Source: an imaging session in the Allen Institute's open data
# Fast motion splits the visual cortex of a running mouse into tiers

Two sheets of neurons lie about 50 µm apart in the primary visual cortex (V1) of this mouse. When stripes drift slowly across the screen, both become more active. When the stripes race past, the sheets part ways. In the shallower one, 235 µm deep, a fifth of the cells prefer the fast motion and answer within about a tenth of a second. In the deeper one, at 286 µm, four cells in five fall below the activity they had on a blank screen. Some 300 ms after the first response, another group of fast-preferring cells switches on near the cortical surface.

Behind this lies a cortex that is busy even when there is nothing to see. Much of what a stimulus does here is to take activity away, both while it lasts and after it has gone.

## The circuit and the experiment

V1 receives the eye's signals through the thalamus. In the textbook account they enter layer 4, rise to layers 2 and 3, and descend to layer 5, with inhibitory neurons restraining each step.

The mouse was a six-month-old female whose neurons, excitatory and inhibitory alike, carried the calcium indicator jGCaMP8s, concentrated in their cell bodies. A two-photon microscope followed 3,524 neurons for an hour, 9.5 times a second, at eight depths in one column 400 µm wide. Judging by cell size and packing, the plane at 48 µm was in layer 1 and those at 84–165 µm were in layer 2/3. The 235 µm plane lay near the border of layers 3 and 4, the small crowded cells at 286 µm were probably layer 4, and the larger cells at 326–372 µm were probably entering layer 5. These labels are estimates.

There was no task or reward. Head-fixed on a running disc, the mouse watched 1,094 drifting gratings in eight directions, each shown for two seconds and followed by one second of grey. Two blocks varied contrast from 5% to 80% at a drift rate of 1 Hz. Two others held contrast at 80% and varied the rate from 1 to 15 Hz, or 25 to 375 degrees per second. Stripe width never changed, so speed cannot be told from flicker rate. The screen stayed grey for six minutes midway, and 26 blank trials among the gratings gave the grey-screen level to which activity is compared. Activity is given as percent change in fluorescence (ΔF/F), which is only roughly comparable between depths.

The mouse hardly stood still. It ran for 94% of the session, at a median of 39 cm/s, and covered about 1.3 km. Everything below describes cortex in that state. The standard result held: cells were tuned to direction, and the population identified the direction of an 80% grating on at least 95% of held-out trials at every drift rate.

## Fast gratings suppress more cells than they excite

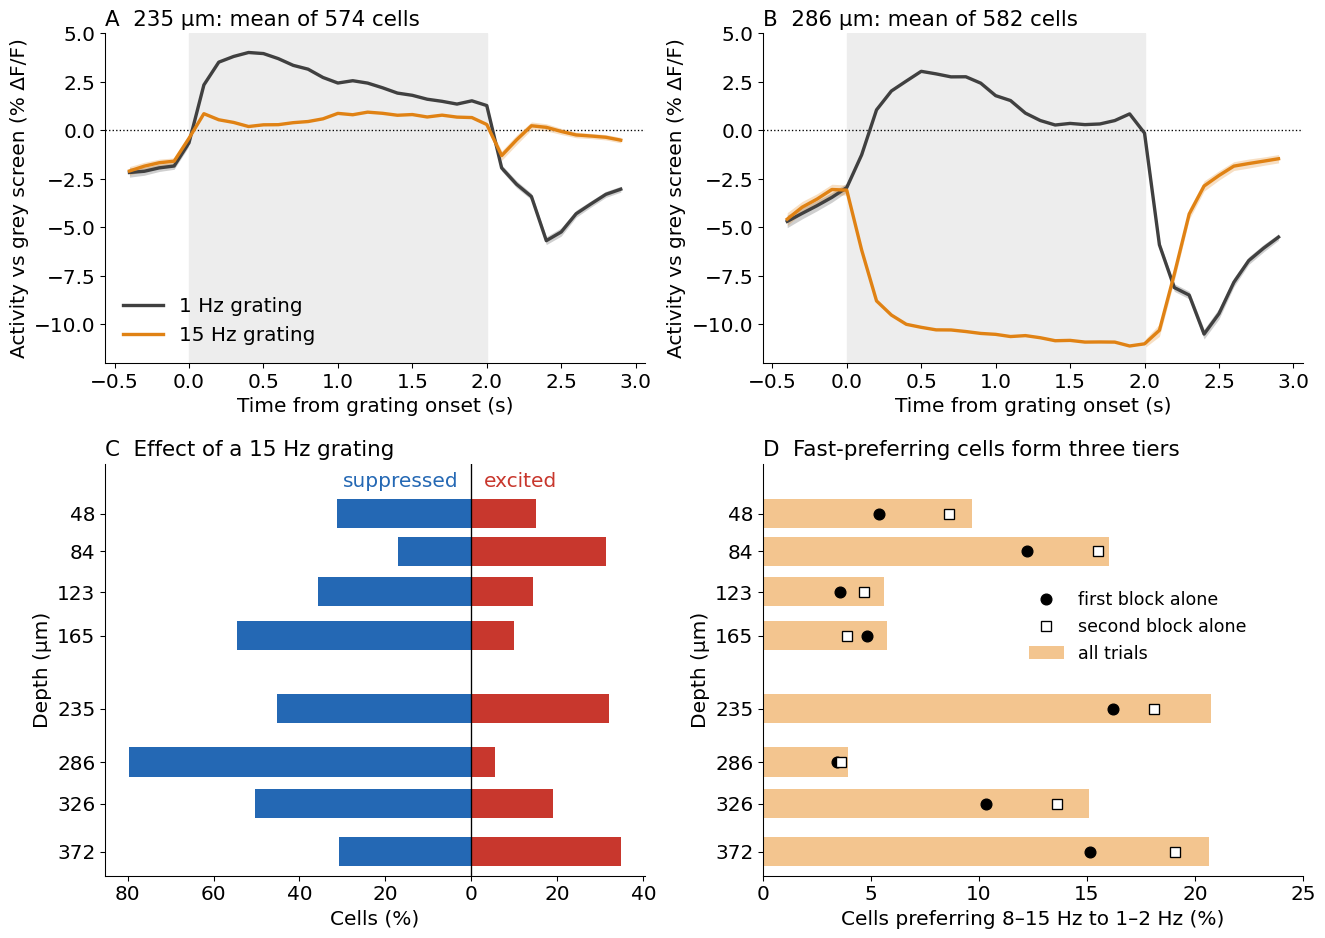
A 1 Hz grating, averaged over directions, excited 55% of all cells and suppressed 10%. A 15 Hz grating of the same contrast excited 20% and suppressed 46%. Mean activity in the column crossed the grey-screen level at about 4 Hz and lay below it at 8 and 15 Hz.

The suppression was deepest at 286 µm (panels B and C). There 80% of cells were suppressed at 15 Hz and only 5% excited. Firing inferred from the calcium signal fell to about a quarter of its grey-screen level. The plane dropped on every one of 108 trials and was halfway down within 140 ms. It settled 10–12% ΔF/F below the blank trials for each of the eight directions, and about 7% below its level during the six minutes of grey. These cells were not simply averse to patterns, since 42% of the suppressed ones were excited by slow gratings. At 235 µm, excitation (32% of cells) and suppression (45%) roughly cancelled in the mean (panel A).

The drop at 286 µm was almost the same whether the mouse ran slowly or fast. It was still present in 71% of cells after subtracting all the glow from the surrounding tissue, the neuropil, and in 77% when measured against the moment before each grating. One qualification is that only an active cell can visibly be suppressed. The 286 µm cells were the most active on grey, with about five times the inferred firing of those at 84 µm, so quiet superficial cells could be inhibited without showing it.

Other work, in anaesthetised mice, shows that V1 favours lower drift rates than its thalamic input does (Camillo et al., 2020). In rabbit V1, fast-spiking inhibitory cells of layer 4 collect input from nearly all nearby thalamic axons, whatever their tuning (Bereshpolova et al., 2020). A possible mechanism follows: fast gratings keep driving such inhibitory cells after they have ceased to drive most excitatory ones. That would explain a suppression that is quick and blind to direction. A withdrawal of steady thalamic excitation could look the same.

## Cells that prefer fast motion lie in three tiers

Across the column, 72% of cells were reliably more active at 1–2 Hz than at 8–15 Hz. Only 12%, or 419 cells, showed the reverse, and four-fifths of those were clearly driven above grey by fast gratings. The fast-preferring cells did not become steadily commoner or rarer with depth (panel D). They made up 16% of cells at 84 µm, 6% at both 123 and 165 µm, 21% at 235 µm, 4% at 286 µm, 15% at 326 µm and 21% at 372 µm. Their share thus changed fivefold across the 51 µm between the two middle planes.

The three peaks appeared separately in two blocks half an hour apart, and the preferences of individual cells correlated at 0.95 between those blocks. The peaks appeared in each quarter of the field, in bright and dim cells, and after allowing for running speed or neuropil. The planes at 165 and 235 µm were scanned at the same instant and still differed more than threefold. Within a plane, fast-preferring cells were scattered among the others with little or no clustering. On this scale, preference for drift rate was arranged by depth.

The tiers may be partly built within cortex. Thalamic axons branch densely 150–250 µm below the surface, which includes the middle tier, but a survey of their terminals found no trend with depth in preferred drift rate (Zhuang et al., 2021). A reasonable guess is that different cortical cell types, settled at different depths, draw selectively on a mixed thalamic supply. With only eight planes, the thickness of each tier is unknown.

## The middle tier answers 300 ms before the upper one

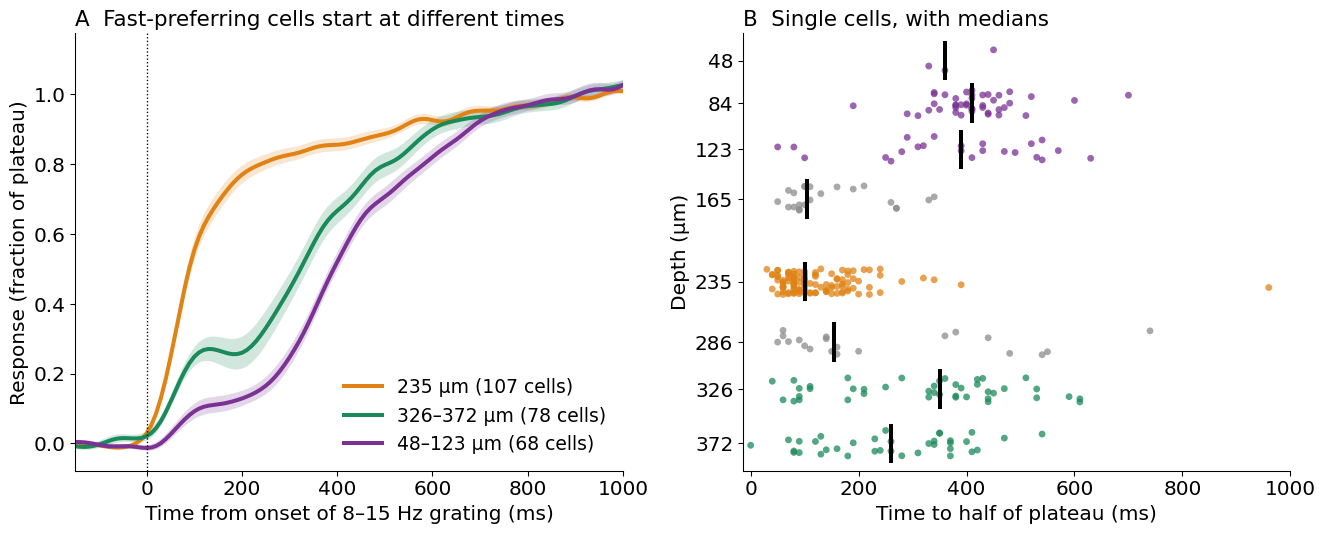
The tiers share a preference but differ greatly in timing. Among fast-preferring cells with responses large enough to time, those at 235 µm reached half their plateau in a median of 100 ms. Those at 48–123 µm took 410 ms. Only 5 of 107 middle cells took longer than 250 ms, against 64 of 68 upper cells. The deep tier held both early and late cells, with a median of 330 ms. Cells kept their place in this order from one block to the next (rank correlation 0.79).

The upper cells were not merely slow reporters of calcium. The 35 that also responded to slow gratings reached half height in 160 ms for those, against 430 ms for fast ones. When a fast grating ended, the upper tier faded only about 50 ms later than the middle tier. The gap at onset also remained among responses of similar size and at both high and low running speeds.

Middle cells carried more detail about the stimulus. They were more selective for orientation, scoring 0.73 against 0.47 on a scale from 0 to 1. Many also followed the passage of individual stripes, a rhythm that can be recovered because the images fell at different moments in each trial. At 8 Hz, 36% of them followed the stripes, and at 15 Hz 16% still did. In the upper tier the figures were 4% and none, although smaller responses make a rhythm harder to detect.

The 235 µm plane also led for slow gratings. Its excited cells reached half height at about 70 ms, against 100–135 ms in the other planes. Short delays and stripe-by-stripe following suggest direct thalamic drive. The presumed layer 4 cells at 286 µm were among the slowest, which fits poorly with a single, uniform input layer.

A delay of 300 ms is far too long for a synapse or two. After a small early step, the upper cells begin their main rise at about the time that suppression elsewhere in the column has taken hold. They may be released when cells that inhibit them fall quiet, or be driven by feedback from higher visual areas. Both ideas are guesses.

## Contrast changes which cells fire more than how much the column fires

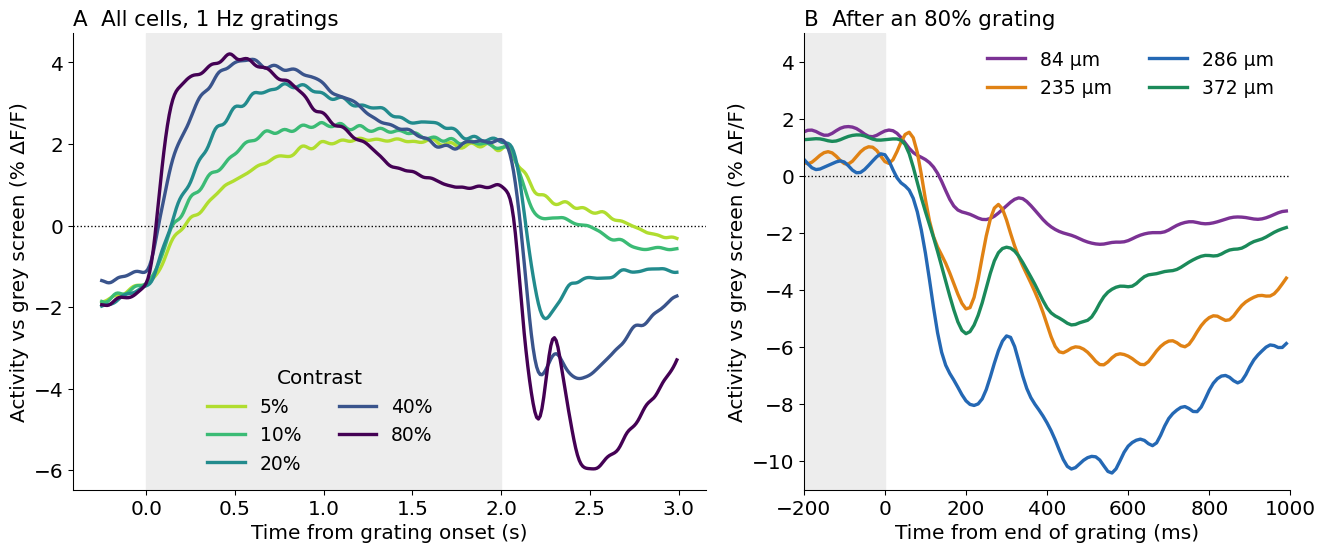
The column was very sensitive to faint patterns. At 5% contrast its activity identified the direction of motion on 87% of held-out trials, where chance is 12.5%. At 10% contrast it reached 99%.

A sixteenfold rise in contrast did not even double the mean response. Averaged over the grating, activity stood 1.7% ΔF/F above grey at 5% contrast, 2.9% at 40% and 2.4% at 80%. Strong gratings produced a larger and earlier peak, but it sagged (panel A). In the last half second, contrasts from 5% to 40% all held the column near 2%, and the 80% grating held it at only 1%. Beneath that modest change in the mean, cells moved apart. From lowest to highest contrast, the share raised by more than 10% ΔF/F by a given grating grew from 6% to 14%. The share lowered by as much grew from 4% to 10%.

Some 211 cells, 6% of the total, were excited by faint gratings and responded less to strong ones. On average their response had nearly vanished at 80% contrast. Over 90% of such cells identified in one block behaved the same way in the other. They made up 10% of cells at 123–165 µm but under 3% at 326–372 µm. A third preferred the direction that by convention is front-to-back, the way the world moves past a running animal. The bias was not theirs alone: 22% of the other cells excited by faint gratings shared it, where an even spread would give one in eight.

This agrees with Millman et al. (2020). They found that faint front-to-back motion recruits VIP interneurons, which disinhibit their neighbours, and a set of layer 2/3 pyramidal cells, while strong gratings recruit somatostatin interneurons. Inhibition that grows with the drive may explain why the mean levels off here.

## The end of a strong grating quiets the whole column

The largest swing in mean activity at high contrast came after the stimulus. About 70 ms after an 80%, 1 Hz grating vanished, activity began to plunge. From 0.3 to 0.7 s it averaged 5.1% ΔF/F below grey, about twice as far as the grating had raised it. Inferred firing was about a third of its grey-screen level. The dip occurred on all 115 such trials in the contrast blocks. Across the session, 64% of cells showed it and only 6% were above grey in that period. With all neuropil subtracted, 44% still showed it.

Unlike the response itself, the dip kept growing with contrast. It was absent at 5% and 10%, and measured 1.4% at 20% and 3.3% at 40%. It was deepest at 286 µm (8.8%), where there was most activity to lose, and shallow near the surface (1.8%). After 15 Hz gratings it was only 1%.

Fatigue of the cells that had just fired cannot be the whole explanation. Tuned cells dipped by 4.6% after a direction that had barely moved them. Another 789 cells with little or no response to any direction dipped by 2.7%. The fall was too quick for a change in blood flow, and it persisted on trials when the mouse did not slow down.

The quiet period had a structure (panel B). Activity reached a first trough at about 210 ms, rebounded at about 290 ms, and sank to a second trough near 470 ms. The rebound appeared in all four blocks and was detectable in 62% of cells at 372 µm but only 7% at 84 µm. The spacing corresponds to one cycle at about 4 Hz. Visual stimuli are known to trigger rhythms of 3–5 Hz in mouse V1 (Einstein et al., 2017), and this could be a heavily damped form of them. A plausible cause is that inhibition, in cortex or thalamus, outlasts the excitation that called it up.

The column had not recovered when the next grating arrived, which is why the curves start below zero. For the first half second, cells driven by that grating responded about a fifth less after an 80% grating than after a 5% one. Yet their sustained response was spared, at 99% of its strength.

## Gratings spur the mouse, and pauses divide the same two sheets

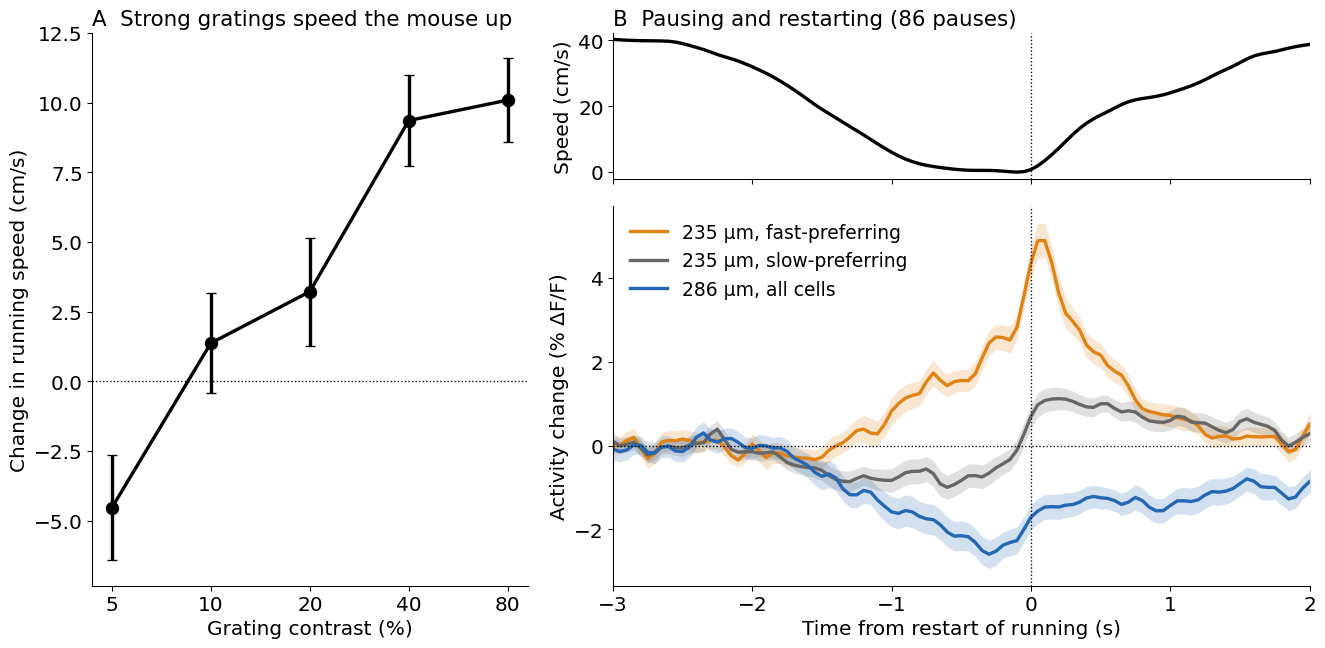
Although nothing was asked of it, the mouse reacted to the screen. It sped up by 10 cm/s during slow 80% gratings (panel A), and by about half as much at 15 Hz. Its speed after strong and faint gratings diverged within about a quarter of a second. The direction of drift made no difference, which suggests arousal more than an attempt to follow the stripes. The mouse tended to slow between gratings, and during 5% gratings it went on slowing, by 4.5 cm/s. These gratings, whose direction V1 encoded well, had no more effect than blanks, though blanks were few. Running speed in turn explained little of most cells' activity. It correlated positively with 31% of cells and negatively with 24%, but the typical correlation was only 0.06 in size.

The brief stops were more revealing. The mouse paused for more than 0.7 s and set off again 86 times, standing for a median of 1.1 s; two-thirds of these pauses fell in the second contrast block. Fast-preferring cells at 235 µm grew more active during the pauses, over and above their usual response to whatever was on the screen (panel B). Between 0.4 and 0.1 s before the disc moved, they were 2.4% ΔF/F above their earlier running level, and they rose in 85% of pauses. They peaked at 4.9% about 0.1 s after the restart, whether the pause had been short or long. Before the restart, the 286 µm plane had fallen by 2.4%, and slow-preferring cells at 235 µm by 0.5%. Fast-preferring cells in the upper and deep tiers did not change.

Randomly shifted times never produced a rise this large. Movement of the brain is an unlikely cause, because intermingled cells in one plane behaved differently according to their visual preference. The rise also occurred in the 11 pauses on a grey screen, although there the slow-preferring neighbours rose a little too and the fall at 286 µm was not significant.

These cells need not be preparing the run. Their slow rise could reflect standing still, and only the sharp peak is clearly tied to the restart. One guess is that the mouse moves its eyes as it pauses and sets off. Rapid eye movements sweep the image across the retina at a few hundred degrees per second, much like the fastest gratings here. They also send V1 a non-visual signal that acts even on a grey screen (Miura and Scanziani, 2022). Eye position was not available to test this.

## What this column suggests

Fast motion and a pause in running both raised the fast-preferring cells at 235 µm and lowered the sheet beneath them. A similar opposition lay hidden in repeats of the same fast grating. Both groups rose and fell with the rest of the column, which left them weakly correlated, at about +0.1. With that shared fluctuation set aside, their correlation was about −0.5, while slow-preferring cells at 235 µm still moved with the sheet below (+0.4). The fast-preferring cells may help to shut that sheet down, or a common input may excite one group and recruit inhibition onto the other. Correlations cannot decide between the two.

The working picture is of a column with a large, steadily active population suited to slow motion, and a small, quick group at middle depth that signals fast motion for as long as it lasts. It rests on one column in one running mouse, with cell types unidentified. Whether other mice have the same tiers, and whether the early and late fast-preferring cells are distinct molecular types, remains open.

